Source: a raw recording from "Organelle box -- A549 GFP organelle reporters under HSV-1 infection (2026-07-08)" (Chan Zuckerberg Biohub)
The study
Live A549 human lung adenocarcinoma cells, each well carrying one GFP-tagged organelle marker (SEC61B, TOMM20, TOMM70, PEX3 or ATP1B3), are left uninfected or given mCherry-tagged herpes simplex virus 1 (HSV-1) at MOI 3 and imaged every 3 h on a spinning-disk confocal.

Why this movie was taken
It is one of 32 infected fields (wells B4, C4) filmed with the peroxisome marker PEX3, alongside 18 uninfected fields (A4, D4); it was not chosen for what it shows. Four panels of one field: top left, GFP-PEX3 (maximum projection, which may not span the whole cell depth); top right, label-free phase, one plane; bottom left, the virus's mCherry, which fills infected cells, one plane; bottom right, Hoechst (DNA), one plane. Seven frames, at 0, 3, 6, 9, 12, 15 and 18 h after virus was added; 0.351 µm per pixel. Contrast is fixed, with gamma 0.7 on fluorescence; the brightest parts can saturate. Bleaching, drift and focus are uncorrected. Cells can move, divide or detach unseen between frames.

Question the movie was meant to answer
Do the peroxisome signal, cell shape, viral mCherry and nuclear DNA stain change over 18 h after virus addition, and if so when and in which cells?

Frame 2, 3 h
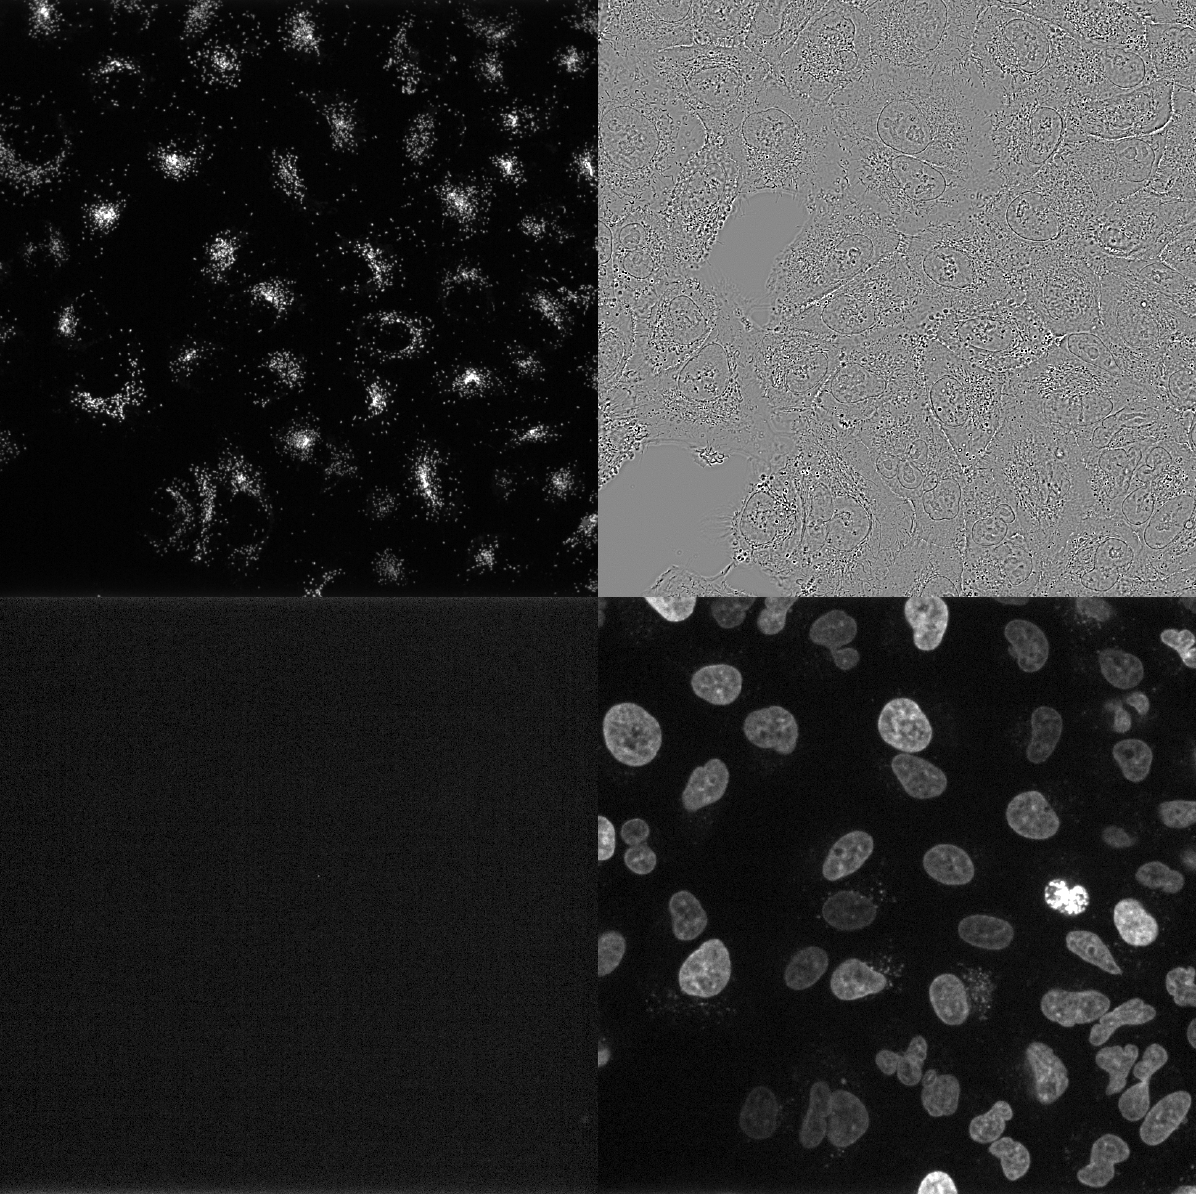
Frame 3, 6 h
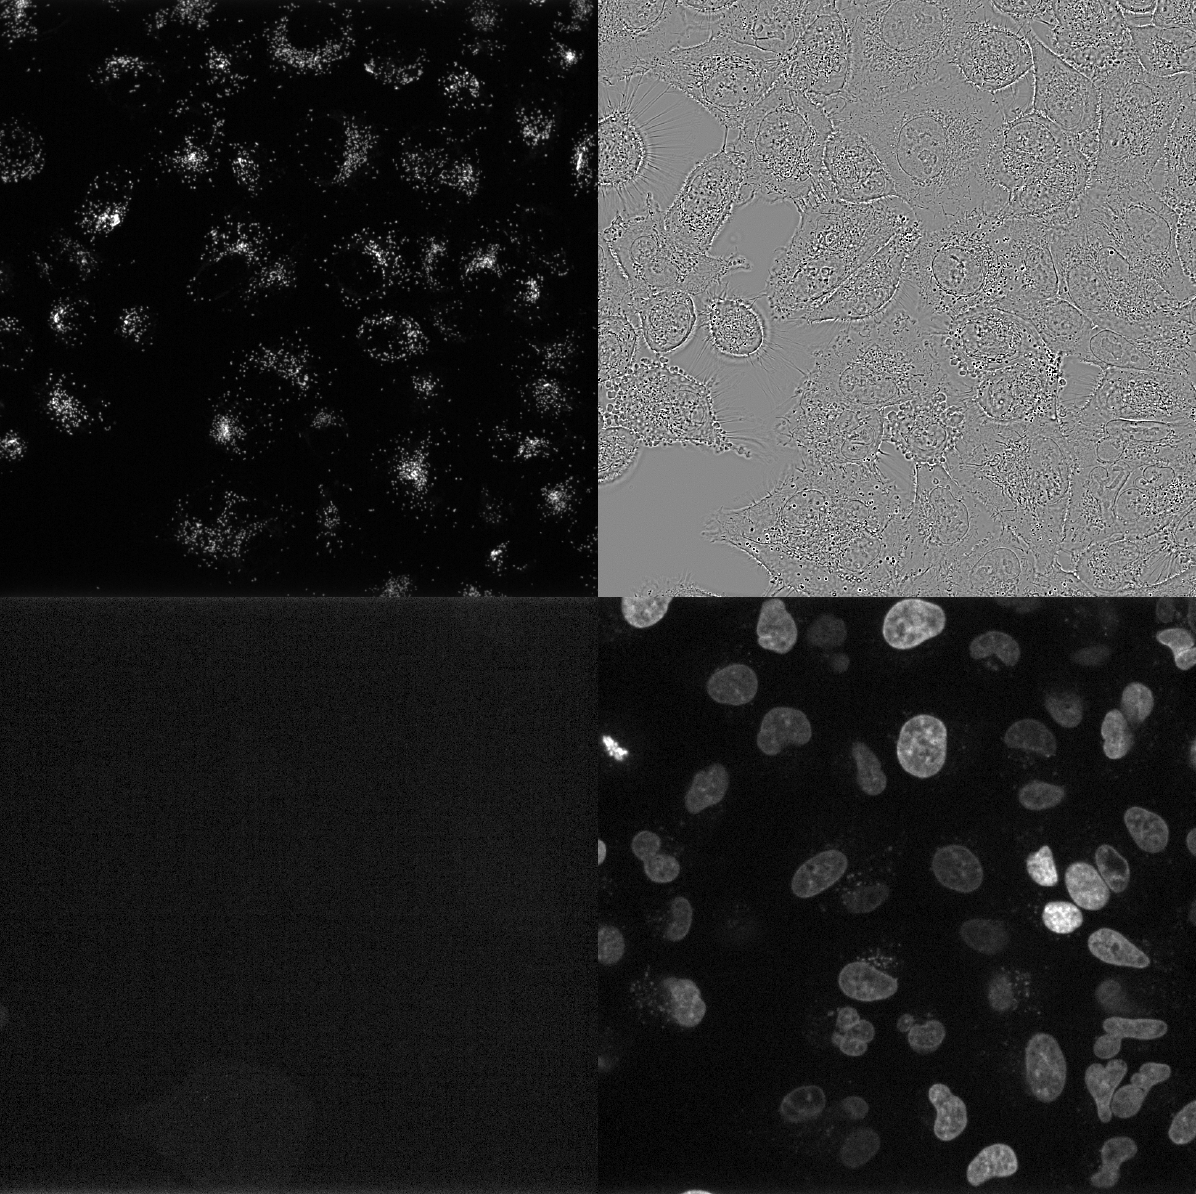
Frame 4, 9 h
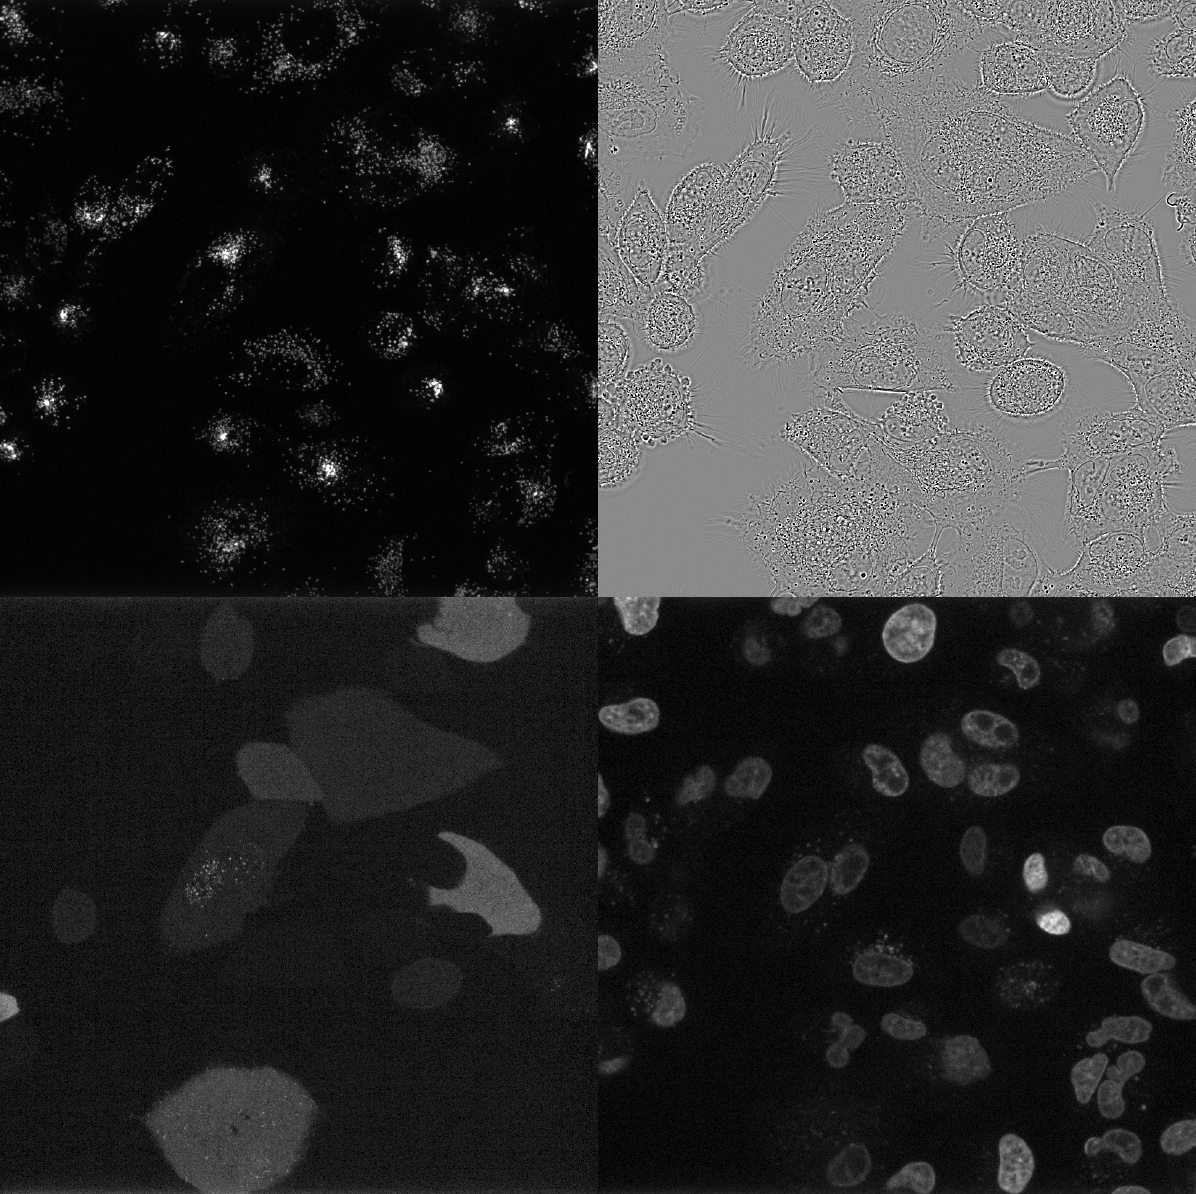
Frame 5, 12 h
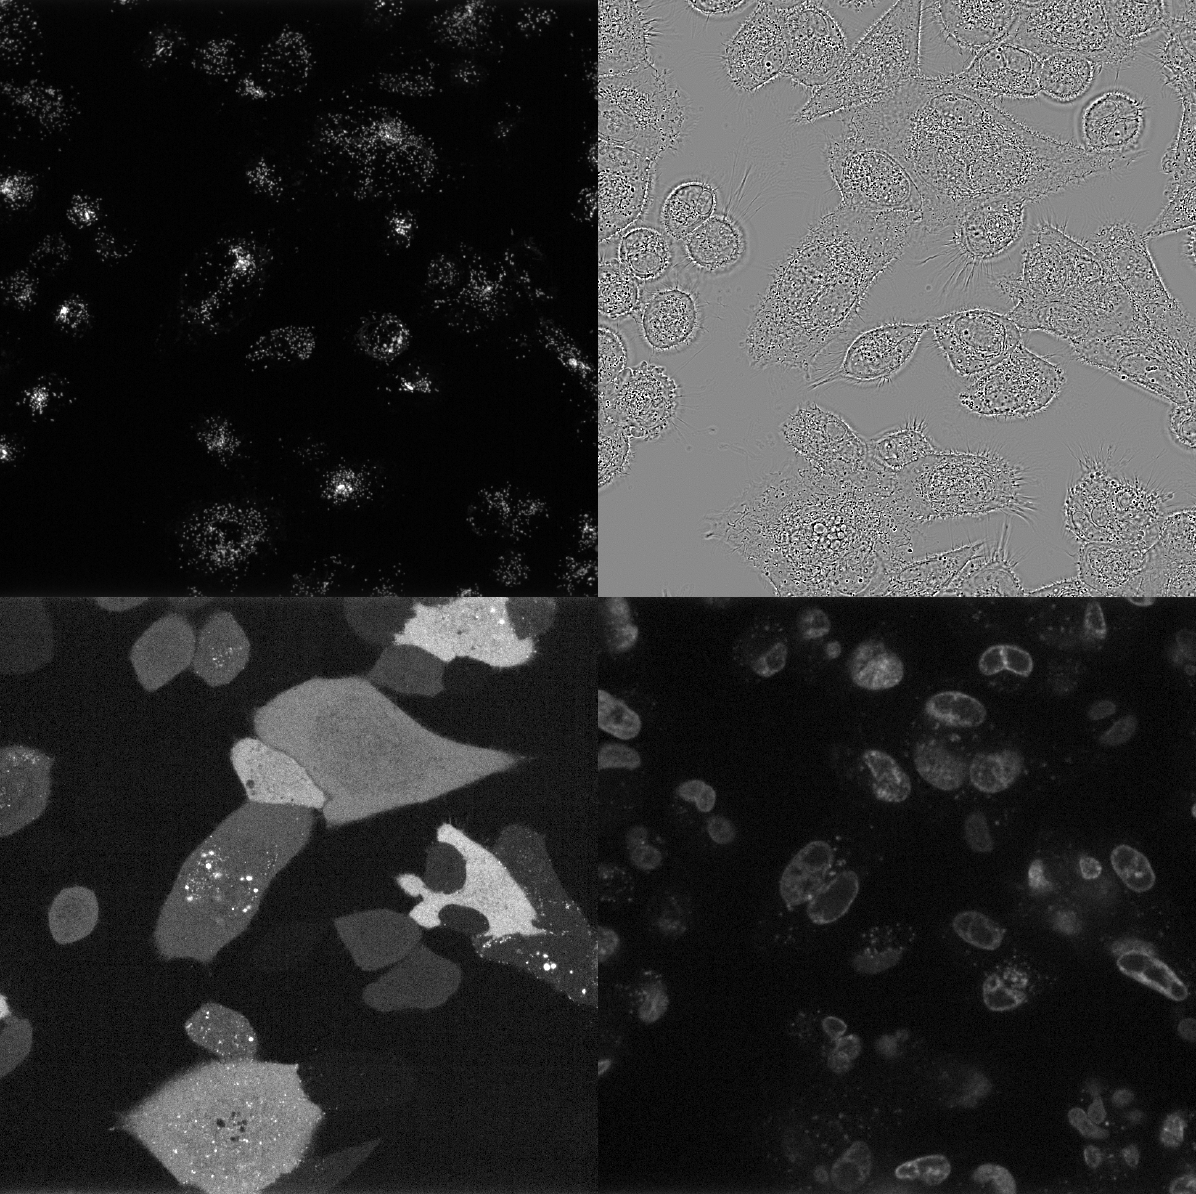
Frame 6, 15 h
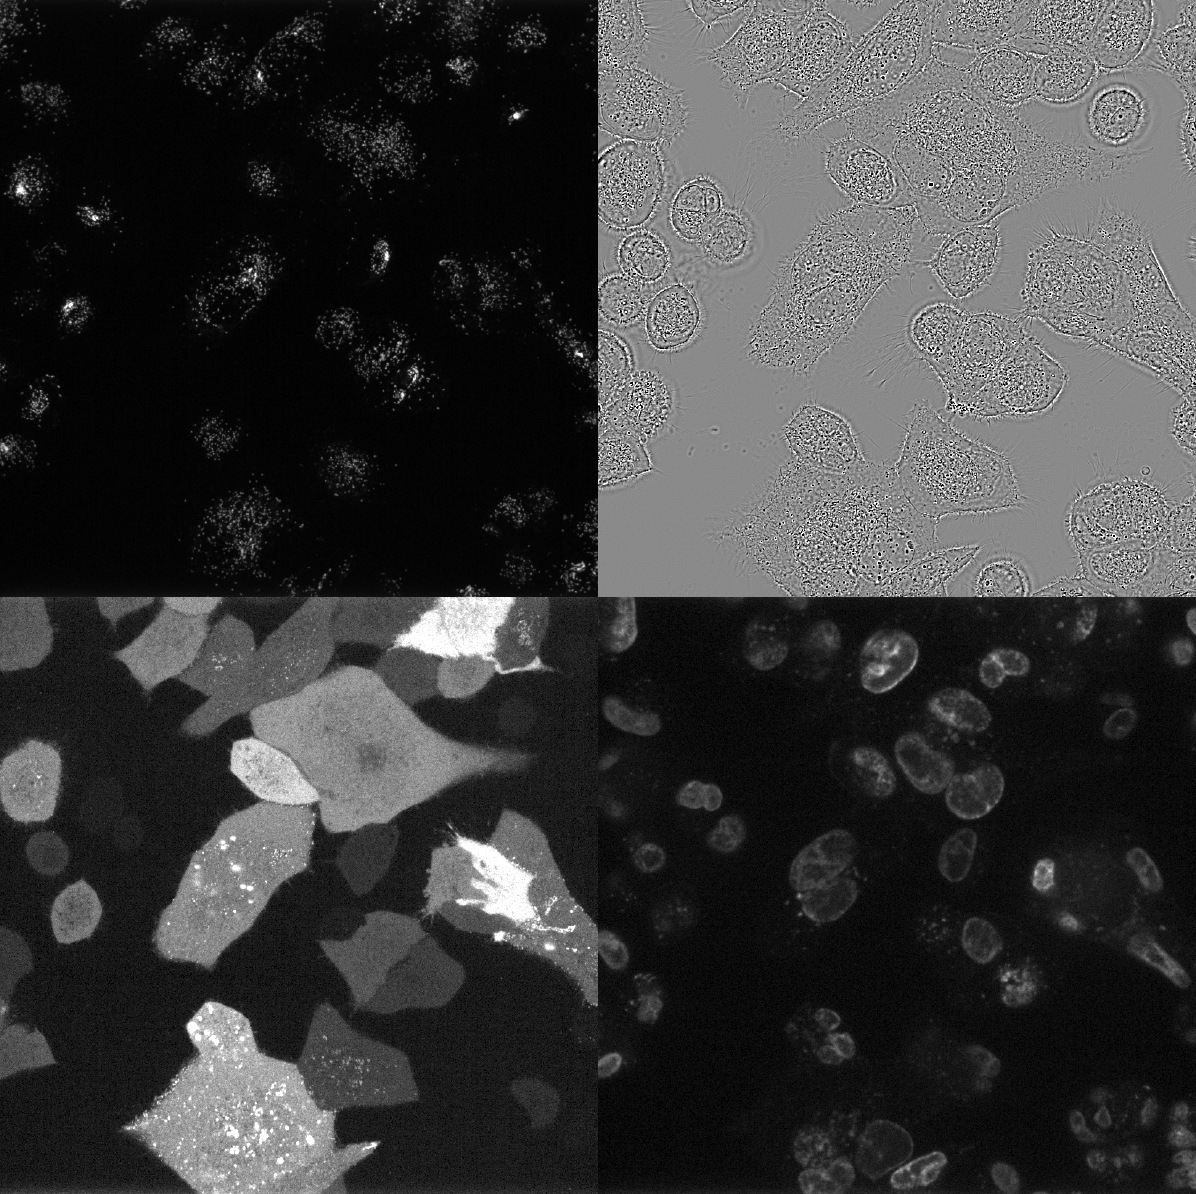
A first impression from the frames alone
Cells round up and retract before viral mCherry is detectable, and some turn positive later. Seen: at 6 h several cells retract onto fibres and gaps open while mCherry is barely detectable in about four cells. By 15 h several rounded, previously negative cells are faintly positive. Conversely, the earliest expressers (broad cell, kite-shaped cell) stay spread for many hours. Shape change and reporter level are therefore partly uncoupled. Early viral products could loosen adhesion below reporter detection, as HSV-1 rounding is known from other work. More speculatively, rounding may mark cells where the virus or the host response holds back expression, or uninfected bystanders reacting to their neighbours.

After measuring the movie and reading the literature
Some cells round up before virus reporter shows
In herpes-infected lung cancer cell layers, many cells that have pulled in and rounded by 6 to 9 hours show no detectable red viral reporter yet, and three followed cells turned red only after they were already round; the cause of the rounding was not tested.

Tests that would decide the cause, an immediate-early stain, inactivated virus and conditioned medium, do not exist in this dataset. What follows is a timing observation.

The observation holds. The layer is nearly confluent at 0 and 3 h. By 6 h several cells at the left have pulled in, leaving retraction fibres; some bleb, and by 9 h gaps open. At 6 h, 0 of 10 rounded or retracted cells has mCherry above the limit set by uninfected frames, while the broad spread cell does. At 9 h, 26 of 38 retracted cells in three fields are undetectable. Of five left-hand round cells followed late, three turn from negative at 12 h to positive at 15 h, and two are negative at 18 h. Direct order is thus shown in three cells over one frame interval; longer lags are suggested by the 6 and 9 h counts but were not tracked. Positive fractions at 9 h are the same in retracted (6 of 16) and spread (3 of 8) cells, so shape and reporter are uncoupled and rounding does not mark restrained expression.

The field-wide effect goes with virus. Cell-free area rises from 6 to 9 h in 4 of 4 infected fields from two wells and falls in the uninfected sparse field; the uninfected confluent field stays closed. In B_4_4 it doubles with 3.5% of the field mCherry-positive, although retraction there had not begun by 6 h. Single round cells also occur without virus, some probably mitotic.

The likeliest cause is ordinary early cytopathic effect in cells whose reporter is still below detection. This is inference. MOI 3 should reach most cells and three followed cells light up, but they could have been infected after rounding. Hoechst texture at 9 h is uninfected-like in reporter-negative nuclei and uneven in positive ones in two fields, but does not differ in B_4_4 at 12 h, and the nuclei were not selected by shape. ICP4-linked Rap1b activation and RhoA activation are candidate routes from other cells. Work tying rounding to late translation points the other way. Bystander pulling or signals could explain cells that never light up.

Single planes, 8-bit display and gamma may hide faint mCherry, so negative means undetectable here. They could not create the retraction.

HSV-1 rounding is textbook; the nearest paper opened reports cytopathic effect from 8-10 h in HSV-1-GFP HeLa cells. Left as new is the cell-by-cell order in a few A549 cells. Practical message: in these movies, a cell without mCherry at or before 12 h cannot be called uninfected. There is no source paper.

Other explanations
1. Bystander retraction by soluble signals or pulling neighbours (about 15% as main cause; may contribute). For: the layer moves together and 2 of 5 followed cells stay negative at 18 h. Against: 3 of 5 turn positive, though they could have been infected after rounding.
2. Repressed or abortive infection marked by rounding (about 7%). For: those 2 cells. Against: 6 of 16 retracted and 3 of 8 spread cells are positive at 9 h, no difference; L3 becomes bright.
3. Mitosis or handling. Uninfected D_4_4 has several round cells with fibres at 9 h, so a single round cell proves nothing and some of the 38 may be mitotic. The field-wide gap opening is not explained: uninfected gaps close.
4. Imaging or excerpting (under 8% for the whole effect). Phase and mCherry are single planes; the GFP projection was not used. A lifted cell may be poorly sampled by one plane, and 8-bit display, downscaling and gamma may hide faint signal, so 'undetectable' means in these movies, not in raw data. But round positive cells are seen in the same plane, background sits at 18-22 grey levels rather than clipped to zero, and retraction itself is plain in phase.
5. The first spread expressers may be large or multinucleate cells (the kite-shaped positive area holds three nuclei at 9 h). Seen in one cell; not tested.

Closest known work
Nearest: PMC6249643 (opened): live HeLa cells with HSV-1-GFP (CMV promoter, MOI 10) by holo-tomography; cytopathic effect from 8-10 h. Same: label-free timing of HSV-1 shape change with a reporter virus. Differs: in the passages read, no per-cell order of rounding against reporter; other cells and MOI. 
PMC10317221 (opened): HSV-1 lacking VP22 makes fibroblasts GFP-positive without rounding; rescue of late translation restores rounding. Same: reporter and rounding uncoupled. Differs: opposite direction, mutant virus. It ties rounding to late protein, which counts somewhat against an immediate-early cause here.
PMC10385634 (opened): ICP4-linked Rap1b activation from 6 h and cytoskeletal change in corneal cells; no live rounding or reporter timing.
PMC8500954 (opened): HSV-1 raises active RhoA and stress fibres in trabecular cells; fixed cells.
PMC6570482 (opened): single-cell variation and abortive HSV-1 infection; no rounding in passages read.
PMC4621119 (opened): paracrine effect of HSV-infected on uninfected cells, on DNA synthesis only.
PMC8310316 (opened): HSV-1-GFP plaques; chromatin condensation and death, not early rounding.
Left as new: the order rounding-then-reporter in three followed A549 cells, and the count of reporter-negative retracted cells at 9 h.

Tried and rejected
Against or neutral to the reading: positive fraction at 9 h is equal in retracted (6 of 16) and spread (3 of 8) cells of the main movie. B_4_4 cell-free area falls from 0.095 to 0.079 between 3 and 6 h, so retraction there starts later. 2 of 5 followed round cells never turn positive. Hoechst texture does not separate positive from negative nuclei in B_4_4 at 12 h, and the core-to-rim ratio separates them consistently nowhere. The second 6 h positive spread cell is marginal (4.52). Round cells exist in uninfected D_4_4. Late area above a fixed mCherry threshold is inflated by diffuse glow at 15 h and later; gap backgrounds were used for cells. Automatic tracking across 3 h was not attempted; positions in a stable left cluster were followed.

